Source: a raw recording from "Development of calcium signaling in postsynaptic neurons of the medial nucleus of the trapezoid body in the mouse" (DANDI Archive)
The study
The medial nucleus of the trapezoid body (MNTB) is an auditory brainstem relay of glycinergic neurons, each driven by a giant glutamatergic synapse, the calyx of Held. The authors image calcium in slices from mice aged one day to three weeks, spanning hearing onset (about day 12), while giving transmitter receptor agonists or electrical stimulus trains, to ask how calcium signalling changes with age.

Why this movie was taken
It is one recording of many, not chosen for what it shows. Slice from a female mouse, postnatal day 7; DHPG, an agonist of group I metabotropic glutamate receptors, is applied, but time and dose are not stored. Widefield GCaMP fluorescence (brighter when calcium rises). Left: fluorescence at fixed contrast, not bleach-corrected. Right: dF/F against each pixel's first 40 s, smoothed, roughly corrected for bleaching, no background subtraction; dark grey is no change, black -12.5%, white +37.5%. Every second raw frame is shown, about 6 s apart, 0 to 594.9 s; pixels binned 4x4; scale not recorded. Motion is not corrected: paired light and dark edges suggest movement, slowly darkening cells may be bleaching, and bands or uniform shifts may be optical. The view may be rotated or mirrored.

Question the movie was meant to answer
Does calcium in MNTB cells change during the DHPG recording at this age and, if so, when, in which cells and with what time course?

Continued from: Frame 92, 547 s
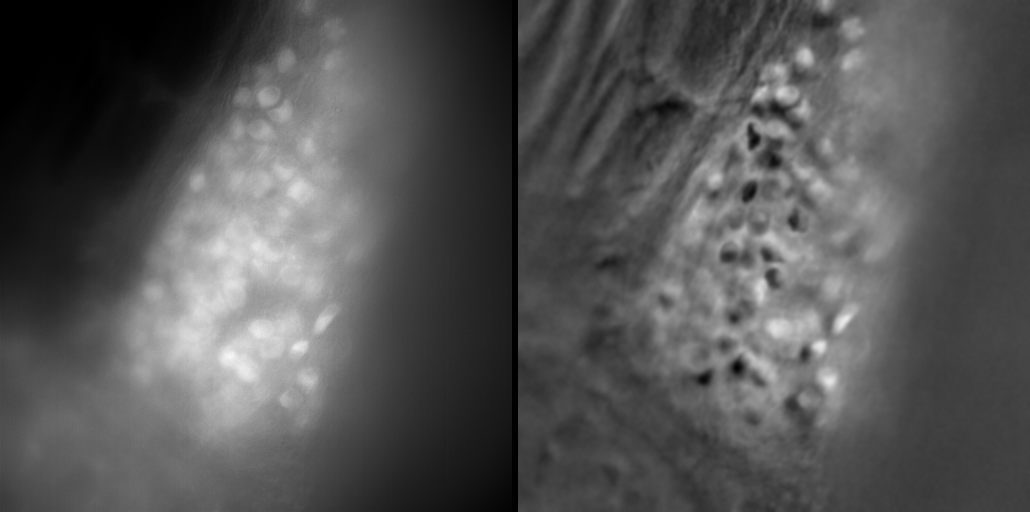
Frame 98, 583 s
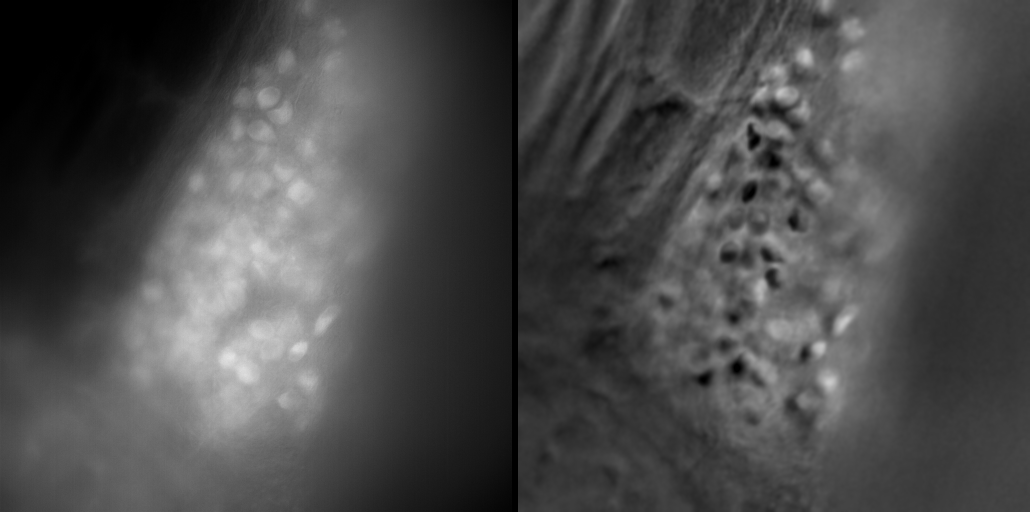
MNTB calcium is settling again: the soma between mid-nucleus and the brighter end keeps unloading after its transient, and no cell makes a secure new rise. This soma and its adjoining partner dim gradually from 547 to 583 s and merge into one pale patch. The soma loses contrast against neighbouring tissue, keeping a little under half of its peak rise, so part of the fall is probably real calcium clearance by extrusion and store reuptake. The tail of over a minute is long beside the roughly 20 s peak, suggesting that weak entry or release continues as the cell recovers.

Near the brighter end, a soma on the flank opposite the fibres looks slightly more filled from about 559 s, but its dark rim leaves focus or movement as likely as calcium. Other tissue-shifted profiles persist. The darkening at 583 s arrives in a single step of 6 s or less across the nucleus and the tissue beyond it, so it is optical rather than calcium clearance. Still no synchronous response marks DHPG action.

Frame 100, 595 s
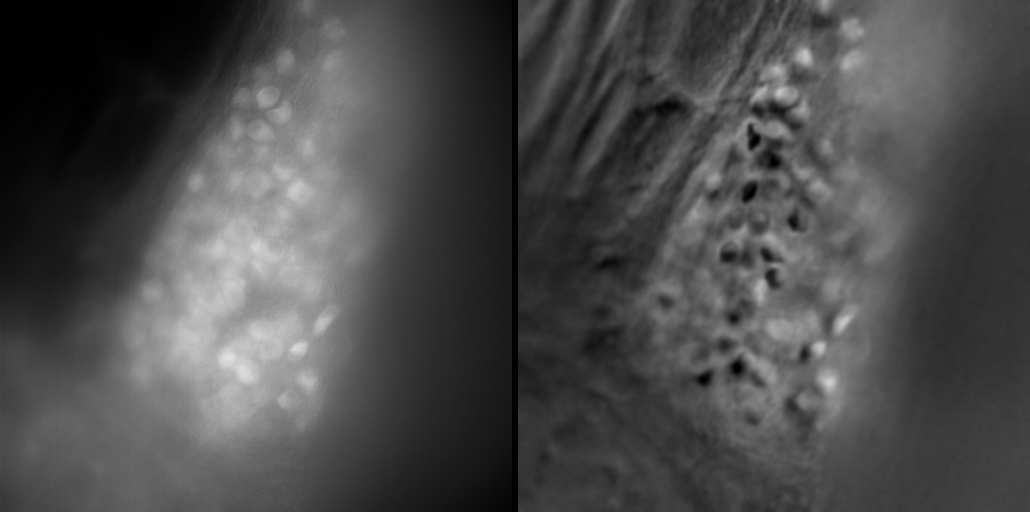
The MNTB ends the recording quiet: no cell clearly starts or finishes a calcium rise between 583 and 595 s. The soma between mid-nucleus and the brighter end and its adjoining partner remain a pale patch at nearly the same level, so their clearance has slowed or levelled off, perhaps because slight entry or store release still offsets extrusion. Optical drift or scattered light could also hold up this small remainder. The other bright profiles keep their tissue-shifted rims and do not change as calcium signals should.

Over the whole recording, this P7 nucleus shows scattered, slow transients in a minority of cells, each seen to respond once, rather than a clear shared response of its somata. That pattern fits cell-by-cell store release, prolonged firing or both. Because the earliest rises began within the first 40 s and the DHPG time is unknown, mGluR1/5 drive and spontaneous activity cannot be separated here.

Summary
MNTB principal neurons normally receive calyx of Held input, but calcium can also rise when mGluR1/5 signalling releases endoplasmic reticulum stores or depolarises the cell. Here a minority of somata raised calcium separately, over seconds to tens of seconds. A mid-nucleus soma rose at 6-12 s, and others followed through about 84 s, several holding for 30 s or more before easing slowly. A soma towards the narrow end climbed from about 150 to 168 s, then declined steadily over several minutes. A soma at the brighter end rose at about 162-192 s. A soma between mid-nucleus and the brighter end ramped from about 258 to 300 s and had lost about half of its rise by 403 s. A different soma about two diameters away peaked near 498-517 s. The somata then ended quiet. Slow decays suggest tapering store release, entry or firing, opposed by pumps, exchangers and reuptake. The nucleus also brightened diffusely at about 80-115 s and 450-510 s, which could be neuropil, deeper cells or focus. Tissue and focus shifted progressively, so many late bright and dark profiles are not secure calcium changes.

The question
Partly. Calcium does change during this P7 recording, in scattered somata with separate onsets and transients lasting from tens of seconds to several minutes. The soma dark at 0 s that then brightens, the narrow-end riser at 150-168 s, the brighter-end riser at 162-192 s, and the two separate somata active from 258 s and from about 463 s are the best evidence. No abrupt, synchronous rise of the somata appears; the two diffuse brightenings are centred on the nucleus but cannot be separated from focus drift and optical change. The movie cannot show that DHPG caused any of these events: its time and dose are unknown, activity began within the baseline, and there is no control. Movement, focus drift and bleaching also prevent a reliable responder count or amplitudes.

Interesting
Extra light not centred on cells spread over the field at about 150-185 s and left at about 305-345 s. Another P7 DHPG recording gained and lost similar light at nearly the same times. It may mark a solution change, perhaps DHPG entering and leaving. The light is sure, its meaning a guess. If right, the rises before 115 s were spontaneous and those at 150-192 s began as the drug arrived. Adding a dye to the drug line, or a vehicle-only exchange, would test this.

A soma was already rising at 6-12 s. If DHPG had not yet arrived, MNTB neurons can generate slow calcium events without cochlear input. The rise is fairly sure, its spontaneity is not. Record a long, timed baseline, then add tetrodotoxin, glutamate-receptor blockers or mGluR1/5 antagonists.

The narrow-end soma peaked and declined while its neighbour stayed near rest, and two nearby somata peaked minutes apart. This suggests cell-specific receptors, stores or input, with little local spread. I am moderately sure of the independence, but not of its cause. Puff DHPG onto single cells during motion-corrected two-photon imaging, with store depletion (cyclopiazonic acid) or patch recording, then stain for mGluR1/5.

